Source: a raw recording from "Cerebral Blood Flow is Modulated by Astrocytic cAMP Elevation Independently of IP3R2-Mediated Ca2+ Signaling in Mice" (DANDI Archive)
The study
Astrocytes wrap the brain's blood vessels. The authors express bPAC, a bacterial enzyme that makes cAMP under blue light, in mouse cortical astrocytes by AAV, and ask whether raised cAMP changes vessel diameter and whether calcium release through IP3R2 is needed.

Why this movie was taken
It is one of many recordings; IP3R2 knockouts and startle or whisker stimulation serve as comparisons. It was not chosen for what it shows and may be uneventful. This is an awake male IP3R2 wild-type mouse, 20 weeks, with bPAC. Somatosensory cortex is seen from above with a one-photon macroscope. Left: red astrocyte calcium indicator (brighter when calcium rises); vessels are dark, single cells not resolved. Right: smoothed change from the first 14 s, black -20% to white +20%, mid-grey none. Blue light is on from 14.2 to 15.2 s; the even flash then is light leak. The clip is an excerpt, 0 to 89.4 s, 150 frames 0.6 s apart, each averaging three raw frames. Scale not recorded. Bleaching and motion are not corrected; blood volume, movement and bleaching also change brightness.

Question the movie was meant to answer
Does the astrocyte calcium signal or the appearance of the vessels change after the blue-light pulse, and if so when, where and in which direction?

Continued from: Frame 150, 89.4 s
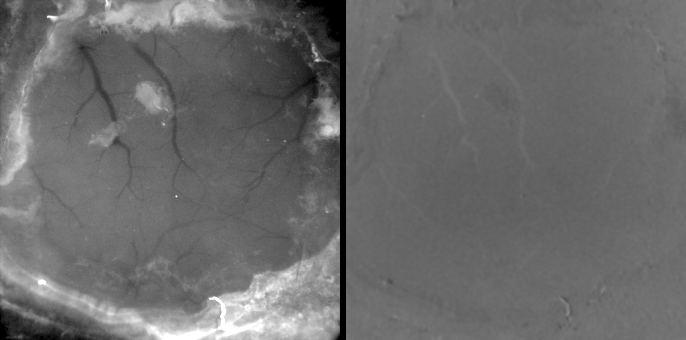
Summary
Astrocytes wrap cortical vessels and respond to transmitters through calcium and cAMP. Here bPAC should raise cAMP directly under blue light, while the indicator reports pooled astrocyte calcium, mixed with blood volume and movement. Until 13.8 s the cortex stayed within about 1% of its average. The flash at 14.4 s was mostly light leak. As it ended, the cortex was left brighter without a travelling front, by about 18% in the lower cortex on one side and 7% in the upper cortex. Over the next second it grew by a further 4% or so everywhere, reaching about 21-22% at 16.2-16.8 s. This probably combines an optical step with calcium release in many astrocytes at once. One tiny focus brightened later, at 17.4-18.6 s, and faded over about eight seconds, probably a local astrocyte event. The tissue signal fell to about 6% by 22.8 s, swung between 6 and 9% until 31 s, dropped to 1-2% by 34 s, partly rebounded, and reached baseline around 48-50 s. The cortex and much of the bone then drifted several percent below their early average. Large vessels paled and darkened in step with the tissue, while the lower stretch of one branch slowly became darker and wider.

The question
The movie answers partly. The signal rises after the pulse across the window: 15.6 and 16.2 s show growth after the leak ends, 18.0-22.8 s the fall, and 48-50 s the return. Calcium is likely, but not the only source. mApple-based red indicators brighten under blue light (PMC3586699, PMC13167472), and the image shifted slightly at 15.6-18 s, so a startle response to the flash is possible. An IP3R2-knockout recording shows a smaller rise of about 4%, which also grew after the light. Another recording from this same mouse, with a stronger leak but no comparable movement, kept only about 4-5%, so leak strength alone does not set the size. One recording cannot assign the rise to cAMP or IP3R2. For vessels, the large trunks show no sustained width change; their transient paling and darkening probably reflect blood content, with movement and stray light mixed in. The lower stretch of the first vessel's branch cast a shadow about a quarter larger from 42 s on, and a tenth or more wider. This suggests a slow local dilation, but in one stretch of one thin vessel. Blue light can also widen arterioles in awake mice lacking an astrocyte opsin (PMC10487464).

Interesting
1. The rise has two parts: a steeply graded step at once, and an even growth of about 4% a second later. The first could be light-brightened indicator, the second calcium from cAMP or arousal. I am fairly sure of the pattern, unsure of the causes. Compare bPAC-free and more IP3R2-knockout mice, with pupil and movement tracking and a cAMP sensor in separate experiments.

2. The region that responded most later fell furthest below its early average, clearly by 70.8 s. The same match of early step and late deficit appears in the knockout recording, so bleaching or another optical effect is likelier than an IP3R2-dependent calcium undershoot. Confidence is moderate. Map indicator and bPAC expression and blue-light intensity, and record pulses without bPAC.

3. After the response decayed, vessels and tissue brightened and dimmed together, and the vessels gained more light than their surroundings in the clearest swings. Shared blood-volume changes could do this, and so could contribute to the apparent calcium swings at 22-34 s. Confidence is moderate. Add haemoglobin reflectance imaging, motion-correct, and measure diameters by two-photon imaging, including the branch that stayed dark.

